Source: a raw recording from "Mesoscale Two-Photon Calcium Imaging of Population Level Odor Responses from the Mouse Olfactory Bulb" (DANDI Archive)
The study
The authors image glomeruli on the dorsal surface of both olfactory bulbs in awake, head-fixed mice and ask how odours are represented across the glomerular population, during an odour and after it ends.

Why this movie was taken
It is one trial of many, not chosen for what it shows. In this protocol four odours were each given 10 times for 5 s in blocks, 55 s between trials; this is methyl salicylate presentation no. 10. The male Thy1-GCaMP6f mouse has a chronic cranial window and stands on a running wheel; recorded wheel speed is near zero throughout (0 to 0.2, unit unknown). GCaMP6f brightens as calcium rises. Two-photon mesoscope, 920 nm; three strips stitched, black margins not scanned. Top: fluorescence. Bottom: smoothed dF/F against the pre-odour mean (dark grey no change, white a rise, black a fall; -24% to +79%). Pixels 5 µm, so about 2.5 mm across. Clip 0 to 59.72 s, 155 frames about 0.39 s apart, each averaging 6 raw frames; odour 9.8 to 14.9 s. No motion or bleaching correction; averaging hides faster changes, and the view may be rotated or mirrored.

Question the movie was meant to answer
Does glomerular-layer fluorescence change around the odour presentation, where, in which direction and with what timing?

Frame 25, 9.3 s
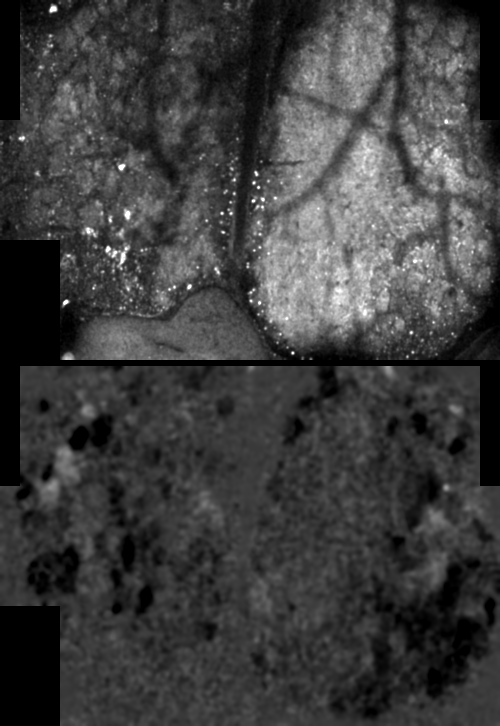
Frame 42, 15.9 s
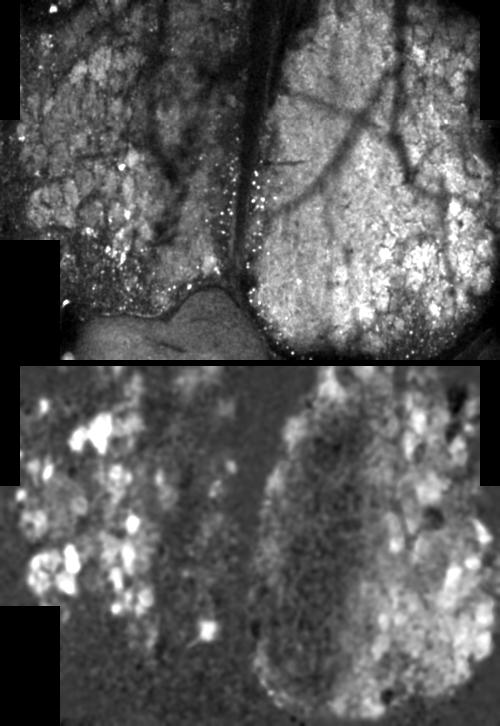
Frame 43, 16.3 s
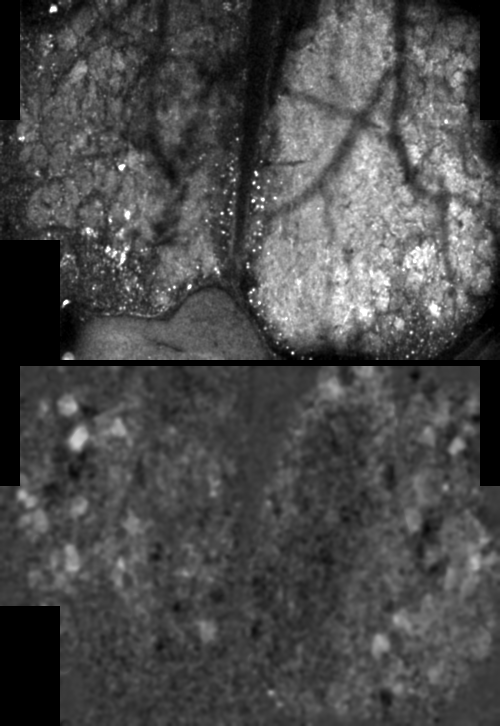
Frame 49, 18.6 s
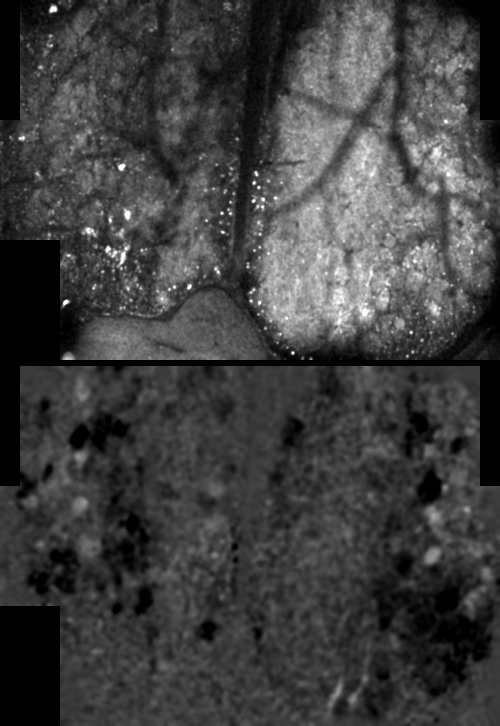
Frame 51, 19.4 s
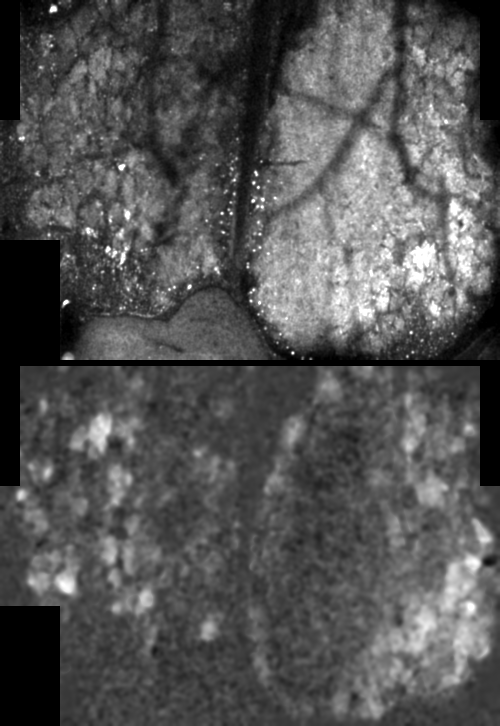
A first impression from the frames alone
A glomerulus that seems to run in antiphase with the shared bursts throughout the trial. In the frames, this site is dark while its neighbours burst (3.1, 6.6, 15.9 s, weakly at 41.1 s). It is raised or pale while they are silent (9.3, 18.6, 47.7, 57.8 s). The notes treat such reversals as separate events, but recurrence at one address suggests a stable sign of coupling. In other work, short-axon and periglomerular cells inhibit neighbouring glomeruli, so active neighbours could suppress this one. An opposite sniff phase is possible but less likely, because each frame averages about 0.4 s. This is inference from selected frames, and the nearby vessel leaves haemodynamic or focal effects open.

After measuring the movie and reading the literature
One glomerulus dips when its neighbours burst
In one recording of a resting mouse's olfactory bulb, one of the small spheres where smell signals arrive dimmed slightly at most of the moments when its neighbours flashed together, but the link is weak, could partly be chance selection, and was not seen in two other sessions from the same animal.

What counts against the claim comes first. The site was not in antiphase in either of two other sessions of the same mouse (r = +0.53 and +0.62; lower at 4 of 11 and 2 of 4 bursts). Correcting for having picked one of 127 lateral patches, its correlation is not significant (P = 0.295). Silencing interneurons, aligning to respiration and checking this session's other trials could not be done.

What is seen: at (436,152) all 8 cited frames have the stated sign, two of them shallowly. Over 155 frames its fluorescence correlates with the opposite bulb at r = -0.25 (uncorrected p = 0.01), while the tissue around it follows at +0.91. At burst onsets it is lower than in bracketing frames in 11 of 11 events with one ROI shape (p = 0.042) and 10 of 11 with another, against 2 of 11 for a nearby burst-following patch. None of its 27 high frames falls in a burst.

'Antiphase throughout' is wrong. In silence it shows no relation to the population (r = +0.09), 14 of its 20 deepest dips happen then, and at 5 of 13 burst peaks it sits above its own median. It has a fast rhythm whose peaks avoid bursts. Five other sites, chosen from the same map, dip at 8 to 11 of 11 bursts, so the case is neither unique nor free of selection.

Could processing have produced it? Motion, sharpness, saturation and vessels do not account for it. Averaging six raw frames could alias respiration; further averaging and alternate frames keep the sign (-0.18 to -0.30), but only raw frames could settle this. Stray light should bias toward the population. Choosing one minute of a session may matter, since the sign differs in other sessions. The site is loosely coupled there too (about 7th and 3rd percentile).

Mechanism is untested. The reader proposed inhibition by neighbours; the far bulb predicts the site as well as the near field and better than the adjacent ring, which favours a shared cause without excluding inhibition. The nearest paper I opened, PMC6030445, found spontaneous sniff bouts depolarising 7 and hyperpolarising 9 of 26 mitral/tufted cells. What is left as new is only the possible whole-glomerulus scale, in one trial. The source-paper passages I read do not mention it.

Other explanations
1. Independent glomerulus picked because it looked extreme, about 38%. FOR: selection-corrected P = 0.295; only |r| = 0.25; own faster rhythm (31% of power above 0.7 Hz against 16%); no opposition within silence. AGAINST: all thirds negative; 10 or 11 of 11 onsets lower; P = 0.055 among weakly coupled patches; out-of-focus light pushes r upward.
2. Lateral inhibition by neighbours (the reader's account), about 10%. FOR: strong lateral inhibition exists but is sparse, 5.3% of tested spots (PMC6367436, anaesthetised). AGAINST: far bulb predicts the site as well as the near field (-0.249, -0.252) and better than the adjacent ring (-0.12), a check. Not excluded, since both bulbs burst together. The decisive test, silencing interneurons, cannot be run here.
3. Opposite sniff phase or respiration aliased by the 0.39 s averaging, about 5%. FOR: its power is relatively high near the frame limit. AGAINST: further averaging over 2, 3 and 5 frames leaves r at -0.29, -0.30, -0.25, and alternate frames give -0.28, -0.18. Raw frames are needed to settle it.
4. Haemodynamic, motion, focus or saturation artefact, about 2%. AGAINST: checks. Slow axial shifts cannot be measured directly in one plane.

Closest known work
Nearest: PMC6030445 (opened). Whole-cell recordings in awake mice; spontaneous rapid sniff bouts without applied odour depolarise some mitral/tufted cells and hyperpolarise others, sign tied to sniff phase. Same: mixed signs during a shared spontaneous state. Left as new: only that it may show at whole-glomerulus scale against a bilateral population, in 1 trial.
PMC3610170 (opened): awake mitral/tufted imaging; fluctuations correlated across glomeruli and sniff-linked. No reversed glomerulus in the passages read.
PMC7378796 (opened): sniff locking by cell type; cites tufted depolarising and mitral hyperpolarising with faster sniffs. Not glomerular antiphase.
PMC6367436 (opened): sparse strong lateral inhibition, anaesthetised, light-evoked. Bears on the inhibition rival.
PMC13116878 (opened): stable glomerulus-specific basal activity; reports levels, not coupling sign.
PMC11908152 (abstract only): interglomerular normalisation model.

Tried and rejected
Motion (regressed in a check: r -0.22), focus proxy, saturation and vessels do not explain the sign. Ring subtraction gives r -0.62 here but also -0.19 in rec_16120028 (0.08 in rec_16120026), and vessel subtraction turns a positive site from +0.22 to -0.43: subtraction can manufacture negative r, so I did not rely on it. So the reader's test 'after neuropil correction' cannot be decided. Correlation maps in a check came from an integer overflow in my script and were redone in a check. Lags: minimum at 0 to +1 frame (-0.26, -0.23), positive humps near +5 to +7 and -6 (about +0.2), as large as the effect almost, not interpreted. Bilateral homologue: r 0.30 only, not claimed. Other trials of this same session were not offered.

